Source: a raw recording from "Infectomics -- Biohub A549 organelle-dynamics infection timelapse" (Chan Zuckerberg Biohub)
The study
Live A549 human lung adenocarcinoma cells carrying fluorescent reporters were filmed on Mantis, a combined label-free and light-sheet microscope, in three conditions: uninfected, dengue virus at MOI 5, and Zika virus at MOI 5, with 81 fields each for this marker.

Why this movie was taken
It is one of many fields in the dengue well (B3), not chosen for what it shows; fields of one well can overlap, so they are not independent replicates. Left: fluorescence, green = CAAX-mScarlet (plasma membrane), magenta = H2B-IFP (nucleus). Right: label-free phase of the same field, one plane. There are 11 frames, 120 min apart, from 5 h to 25 h after infection (taking the archive's 'hours post perturbation' as the first frame); 0.260 µm per pixel. No channel reports which cells are infected. The fluorescence is a projection that may not span the cells' whole depth, shown with gamma 0.7 and fixed contrast; the brightest parts can saturate. Bleaching, drift and focus were not corrected. Machine-predicted channels are not shown.

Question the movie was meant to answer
What, if anything, changes in the cells' membranes, nuclei and label-free appearance over this period in the dengue well, and does it differ from the uninfected and Zika wells?

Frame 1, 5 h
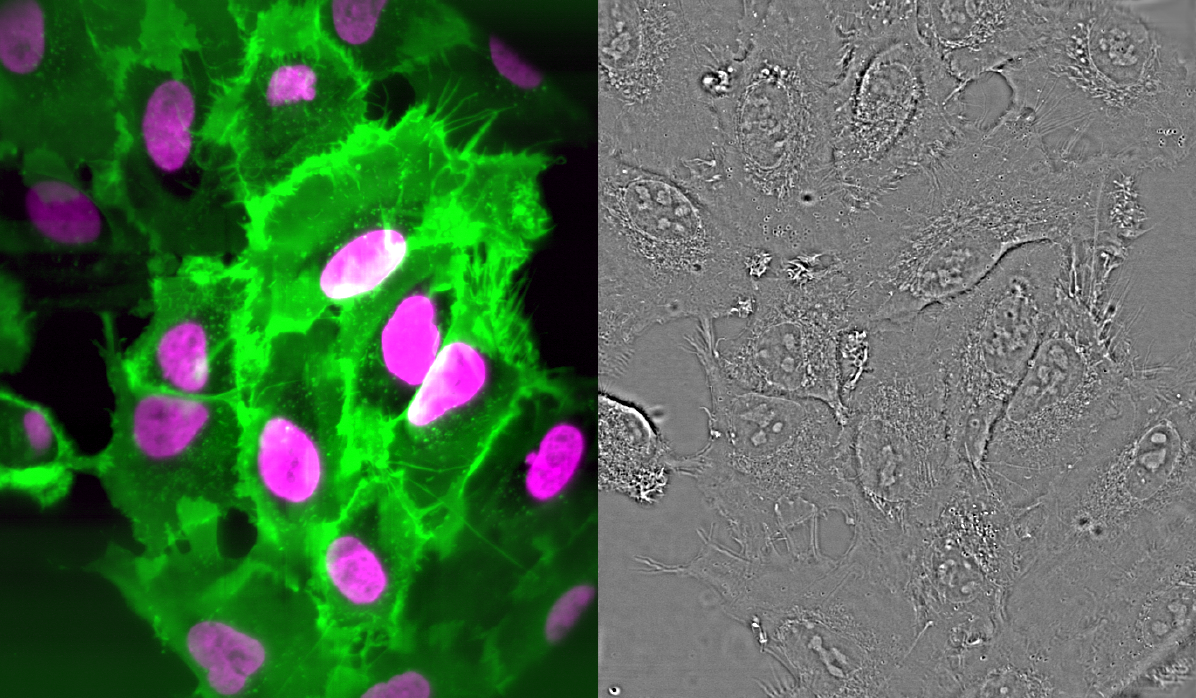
These A549 cells, derived from human lung adenocarcinoma, form a flat, incomplete epithelial sheet, gripping the substrate and overlapping at their margins. The lipid-anchored CAAX reporter marks the plasma membrane, brightest where edges ruffle, overlap or bristle with thin protrusions, probably filopodia and retraction fibres. Scattered CAAX puncta are probably endocytic vesicles. H2B reports chromatin, and phase adds nucleoli and the granular organelles crowded around each nucleus.

In other work, dengue virus enters by endocytosis, fuses from acidified endosomes and copies its RNA on remodelled ER membranes near the nucleus, with new virions typically appearing from about 12 to 24 h. The movie asks whether that hidden programme, and the host's response to it, eventually alters cell shape, chromatin or cytoplasm.

At 5 h most cells look healthy: well spread, with smooth oval nuclei, distinct nucleoli and intact membranes. One cell near the top has compact, blocky chromatin, possibly entering mitosis, and a nucleus at the right is lobed. A cell beside the gap at the left is thicker and less spread, for reasons one frame cannot settle. Reporter brightness varies between neighbours, most simply through unequal expression, so it says nothing about infection. This is a baseline, not evidence that cells are uninfected.

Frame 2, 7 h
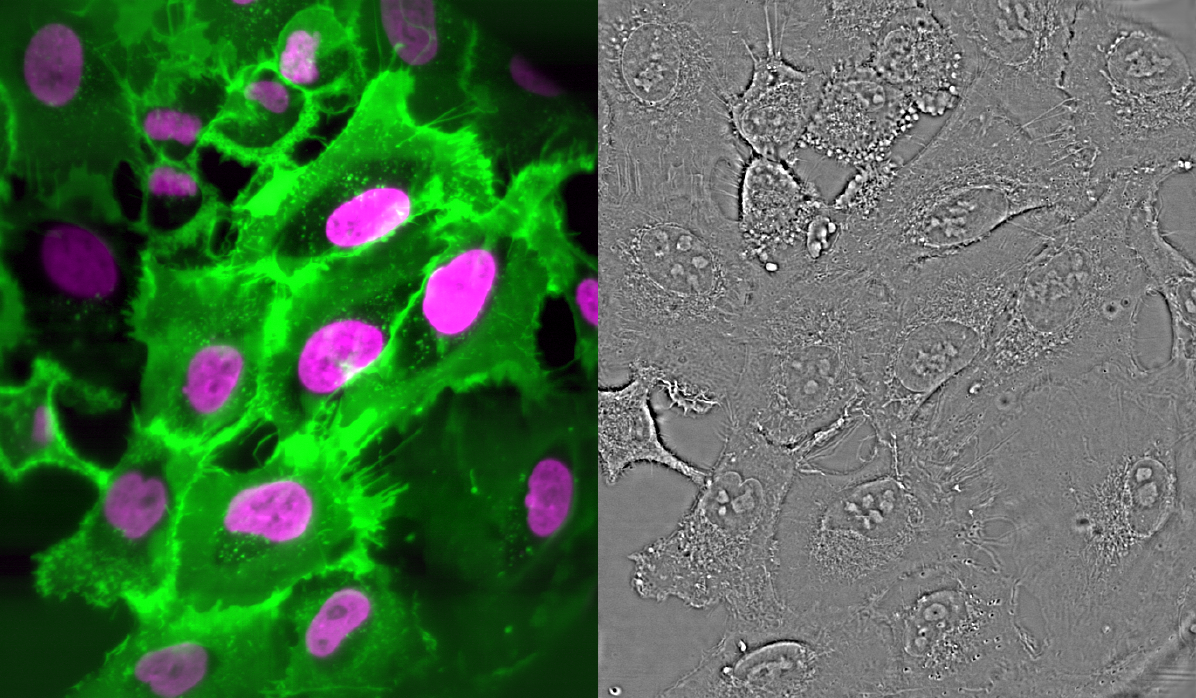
The cells are still proliferating and moving. Near the top, where two nuclei stood at 5 h, one with blocky chromatin, there are now two pairs of small, compact nuclei in thick, granular, poorly spread cells. Two divisions probably finished within these two hours, which supports the earlier suspicion of mitotic entry. The daughters seem to be still re-spreading: their edges carry small bleb-like bumps, and gaps have opened around them, probably because rounding cells pulled away from their neighbours. Early apoptosis could also give small nuclei and blebs, but the pairing and lack of fragmentation favour division.

In the centre, two overlapping cells have slid apart, their nuclei now separated by a CAAX-rich border, as expected of motile, loosely attached A549 cells. The thick cell at the left gap has drawn out tapered processes, so it is alive and remodelling its adhesions.

Other nuclei keep smooth chromatin and nucleoli. Any dengue replication under way has not visibly stopped division or movement here.

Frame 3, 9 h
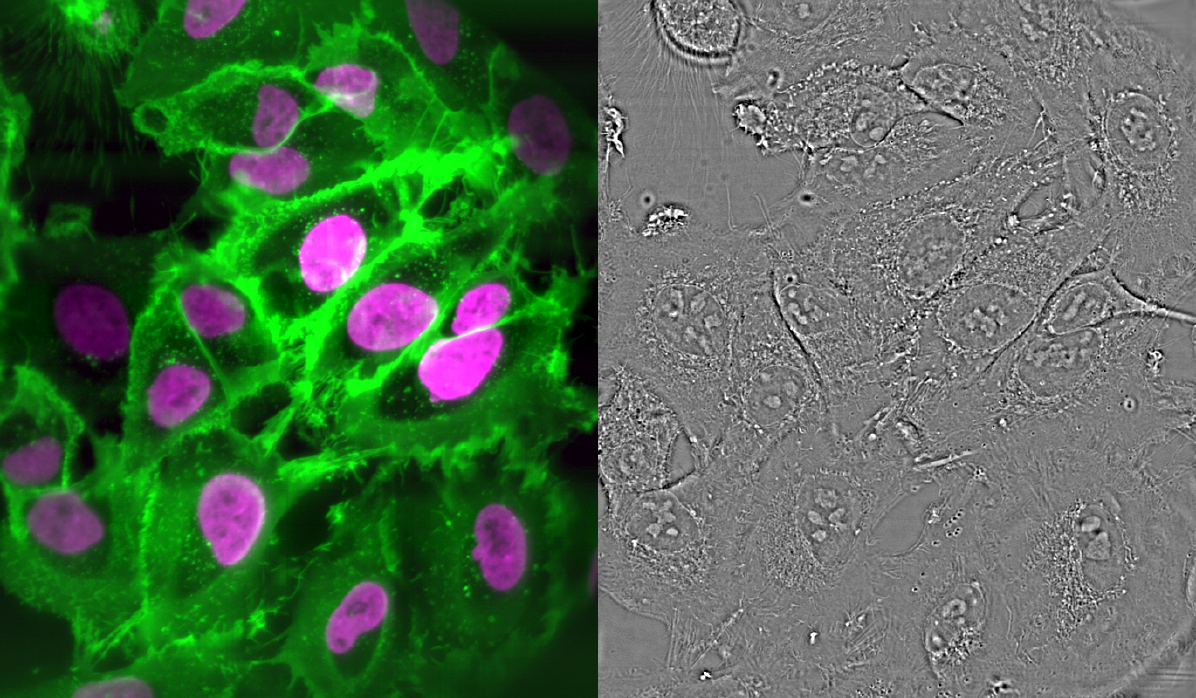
The sheet is still dividing and rearranging. Near the top, the presumed daughter cells have flattened, and at least three now show oval interphase nuclei with nucleoli and continuous CAAX borders. Two of them are joined by a faint H2B thread about 6 µm long that reaches a pointed tip on one nucleus. This is probably a chromatin bridge, so that pair did divide, but with some chromosomes still tangled or fused. It supports division over early apoptosis, though two-hour steps leave the fourth daughter untraced. At the upper left, a cell has rounded up in phase, with retraction fibres still anchored where its margin used to be. It is probably the previously flat cell there entering mitosis, but its H2B is too indistinct to show condensed chromosomes, so rounding before death remains possible.

A narrow cell from the right edge has probably crawled inward, trailing a long tail, to press against a central cell; the CAAX line between their nuclei marks the contact. Left of centre, two similar nuclei flank a straight new border, either a fresh division or a migrant's arrival. The thick left cell has spread, partly closing its gap.

No infection-specific change is evident.

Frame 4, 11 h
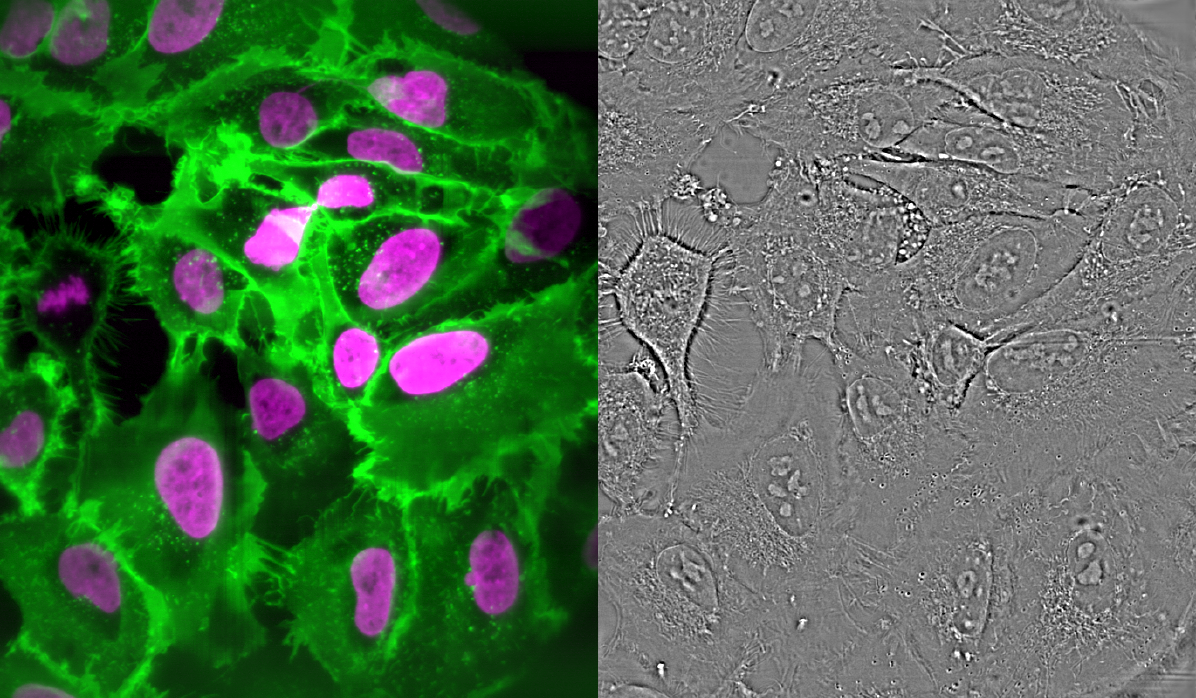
Division now has direct evidence: the flat cell left of centre, which had an intact interphase nucleus at 9 h, has contracted into a thick body held by a fringe of retraction fibres, and its H2B is condensed into an irregular band. This fits prometaphase or metaphase, with the fibres keeping it anchored while it loses spread area.

The thin chromatin bridge between the daughters near the top has stretched as they moved apart, from about 6 to about 20 µm, and one nucleus is drawn to a point where the thread meets it. Below them, one strongly H2B-positive nucleus has apparently given way to two smaller ones whose H2B still touches at a CAAX-rich point, probably daughters. A cluster of vesicles or blebs at their margin in phase could be post-mitotic or stress-related. At the upper left, where the rounded cell was, two flat nuclei with nucleoli now lie side by side, so mitosis is more likely than death there.

The narrow migrant seems to have crawled on past its neighbour, and the similar pair left of centre has separated as gaps opened around it. Cell-cycle progression and motility therefore persist, with no clear cytopathic change by 11 h.

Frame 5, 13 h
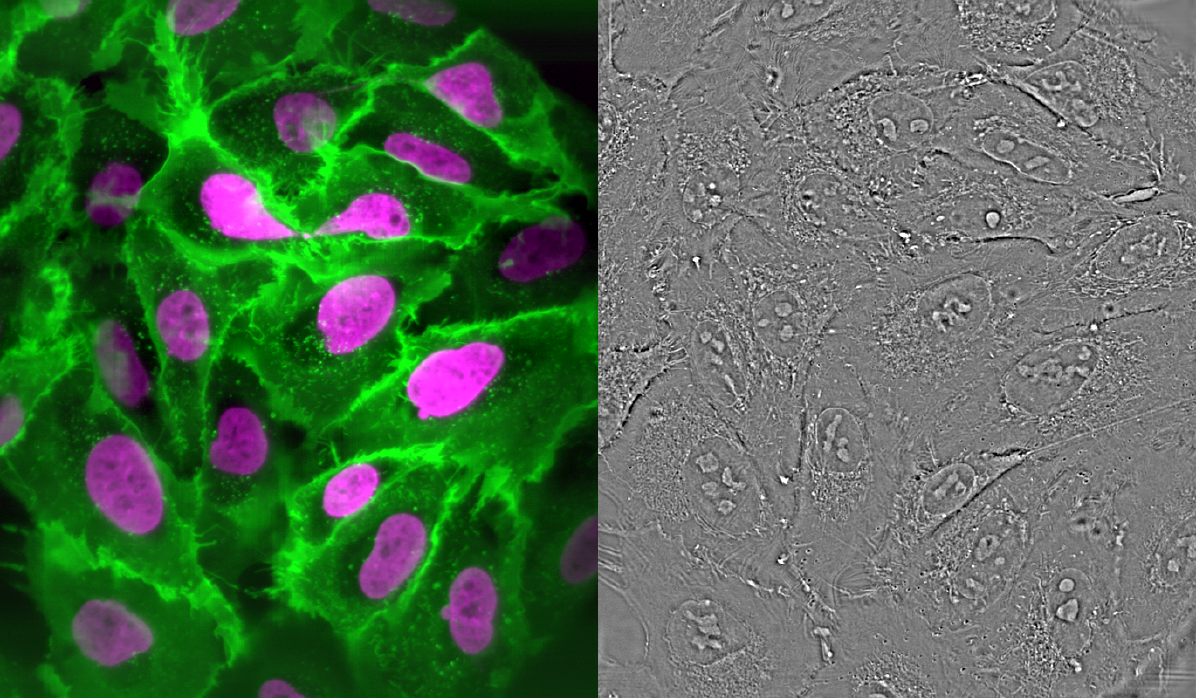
The two H2B-rich nuclei in the upper centre are probably sisters that failed to separate cleanly. As their cells spread and moved apart, both nuclei were drawn into teardrops whose tips taper towards the same point where they met at 11 h, and faint H2B runs on between the tips through a small bead. This is most likely a chromatin bridge, left by fused or still-entangled chromosomes, pulling on both nuclei. The thinner bridge between the pair above them has also lengthened, to about 30 µm, and crosses a CAAX border into the neighbouring cell. Chromosomally unstable cancer cells such as A549 form bridges without infection, and similar threads occur in this study's uninfected well, so dengue need not be involved. The vesicle cluster beside the brighter pair is gone, which favours a transient post-mitotic state over progressive death.

The cell in mitosis at the left has probably finished dividing: its rounded body and condensed chromatin have given way to two similarly dim interphase nuclei with nucleoli. Spreading cells have closed most of the neighbouring gaps. The narrow migrant has apparently crawled down beside another cell, still trailing its tail.

The sheet is becoming more continuous, with no clear cytopathic change at 13 h.

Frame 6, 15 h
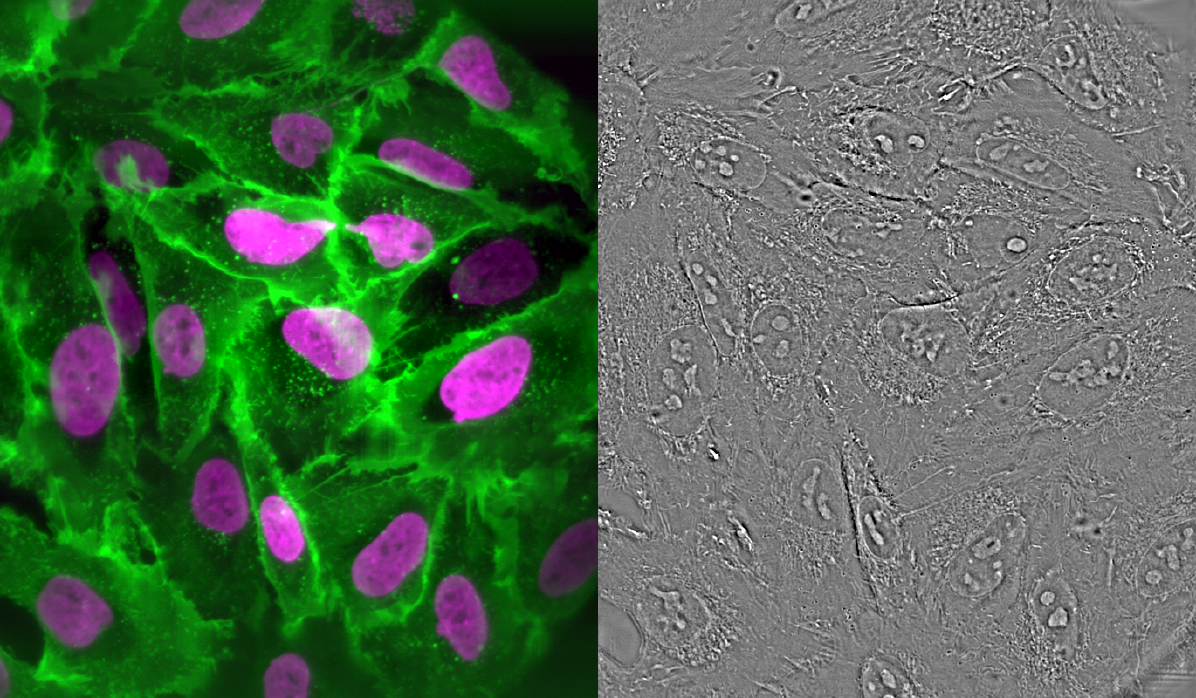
The strain on the presumed sister nuclei seems to have eased. Their bodies have moved slightly closer and rounded up, leaving a blunt tongue on one and a narrow peg on the other, with a lobed margin on the peg-bearing nucleus. The two projections still point at each other, now across a CAAX-rich border, so membrane probably separates the daughters around the old bridge site. Whether chromatin still crosses is unclear: the bridge may have broken, thinned below detection, or lie outside the imaged depth. Both cells remain spread, with no sign of death. The pair above them is still tethered, its thread now about 40 µm long and kinked as those cells migrate apart, so one bridge is stretching while the other shortens.

The narrow migrant has crawled further and turned, squeezing between neighbours as a spindle. At the left, a large-nucleus cell has probably advanced against a dimmer neighbour, whose nucleus now looks narrower, as sideways crowding could cause.

CAAX puncta beside the central nucleus look more concentrated, probably endosomal or Golgi-related membranes, but that is not specific to dengue. No clear new mitosis or cytopathic change appears at 15 h.

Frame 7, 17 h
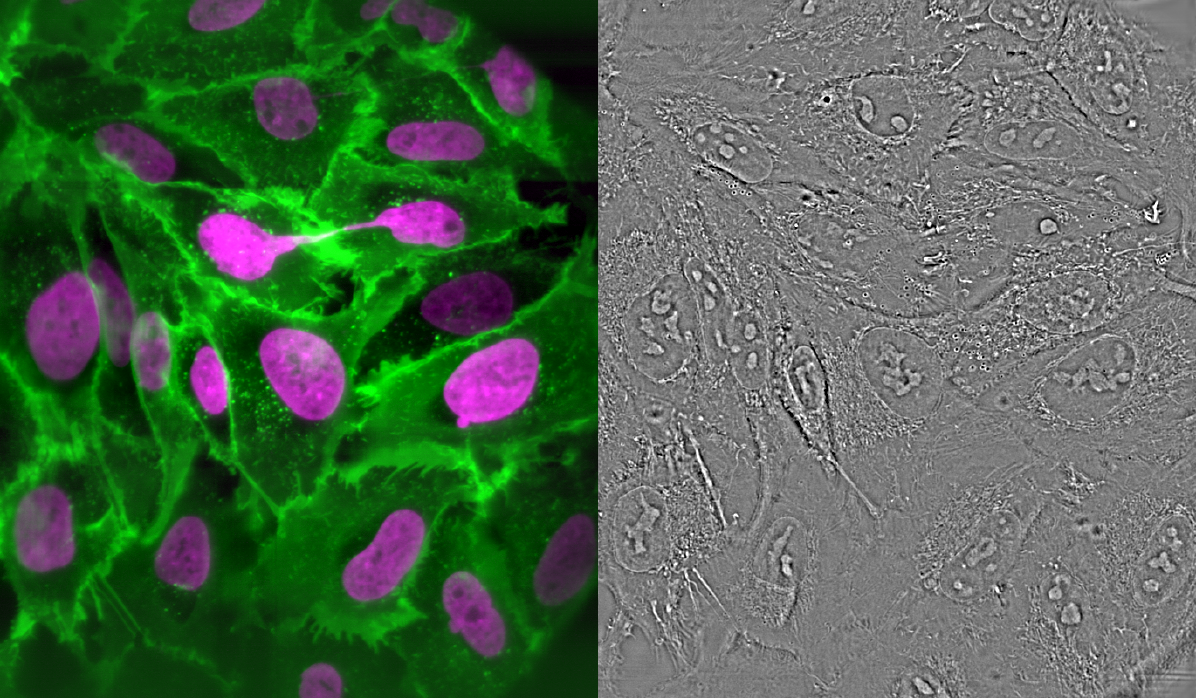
The presumed sister nuclei are still tethered: H2B again runs between their stalks, with only a faint pinch near the middle, which answers the doubt at 15 h about whether chromatin still crossed. As the nuclei moved apart, the bridge probably stretched and thinned, with its chromatin drawn from the tapered stalks. CAAX overlaps the thread, so membrane may sheathe it, although projection could superimpose the two. The pair above is in a similar state but more extreme: its bridge now spans nearly 50 µm and its middle has faded almost to background, as expected of a thread close to its limit. All four cells remain spread and alive, as is known for bridges that persist for many hours in interphase (PMC7347108).

The narrow migrant has apparently reversed, travelling more than two nuclear lengths, about 40 µm, back up between its neighbours, its thin tail now behind it. The dim nucleus beside it is narrower, probably squeezed between the migrant and the cells to its left. The lower-left cell has also moved up, leaving straight retraction fibres.

The CAAX puncta beside the central nucleus persist. No clear cytopathic change appears at 17 h.

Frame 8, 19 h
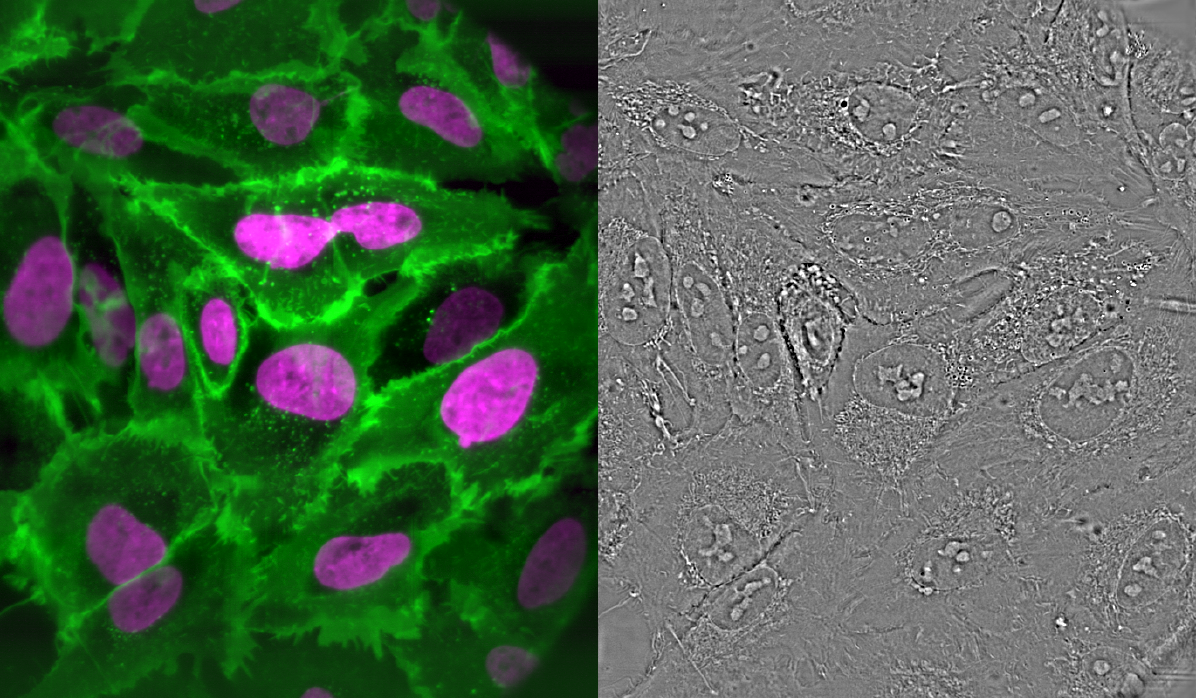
The two bridged pairs have met opposite fates. In the H2B-rich pair, the nuclei have been drawn back together, the long thread shortening to a narrow H2B neck, so this bridge has recoiled rather than snapped. The CAAX-rich border between them at 15 h is largely gone, and one membrane outline encloses both nuclei, with only faint strands near the neck. In other cells, unresolved bridges can make the cleavage furrow regress, leaving one binucleate cell (PMC8699595). That is the likely reading here, though tight overlap could mimic it.

In the pair above, the stretched thread has probably broken: a stub about 12 µm long projects from the flat upper-centre nucleus and a shorter, bent one from its sister. Actomyosin pulling breaks such bridges in other cells, with a typical lifetime near 10 h (PMC7347108), and this one lasted roughly 10 to 14 h.

The narrow migrant has pulled in its tail and become a short, thick, granular cell; its smooth chromatin argues against mitosis so far. At the lower left, two separate cells have crawled together, a CAAX line marking their contact.

The cell with the dimmest central-right nucleus looks more granular in phase, perhaps through retraction or organelle clustering. Dengue-induced remodelling is possible, but unproven.

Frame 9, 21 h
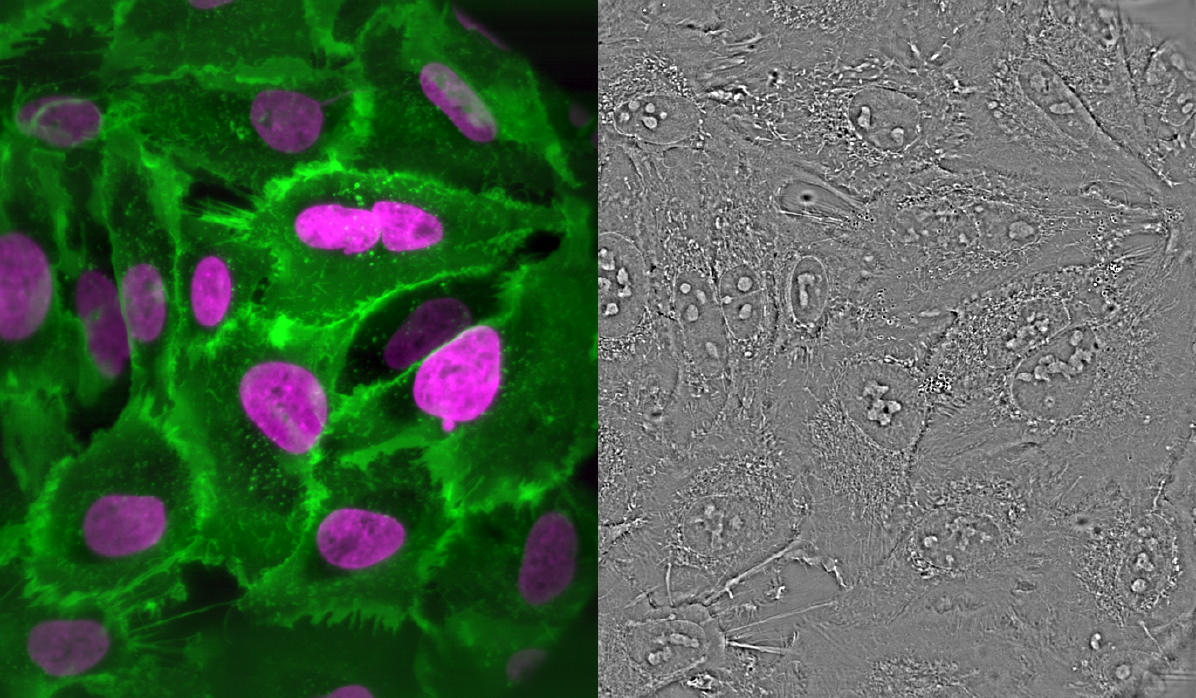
The bridged sisters now behave as one binucleate cell. Their nuclei have gone from being joined by a neck to lying flush along a narrow cleft, with no CAAX border between them, and the pair has shifted together inside a single outline, leaving a gap and retraction fibres at its left margin. This strengthens the case for furrow regression over overlap. Whether the nuclear envelopes are still connected cannot be resolved.

The narrow migrant has flattened again. Its thick, granular body has given way to a thin cell with an oval nucleus and an elongated nucleolus, so the 19 h contraction was a reversible pause in migration, not mitosis or early death. The lower-left pair has separated, pulling out retraction fibres as a gap opened, so that contact was weak.

On the right, the strongly H2B-positive nucleus keeps its small bud, probably a nuclear bleb, and presses against the dim nucleus, which has narrowed. The dim cell remains granular but intact. No clear cytopathic change appears at 21 h.

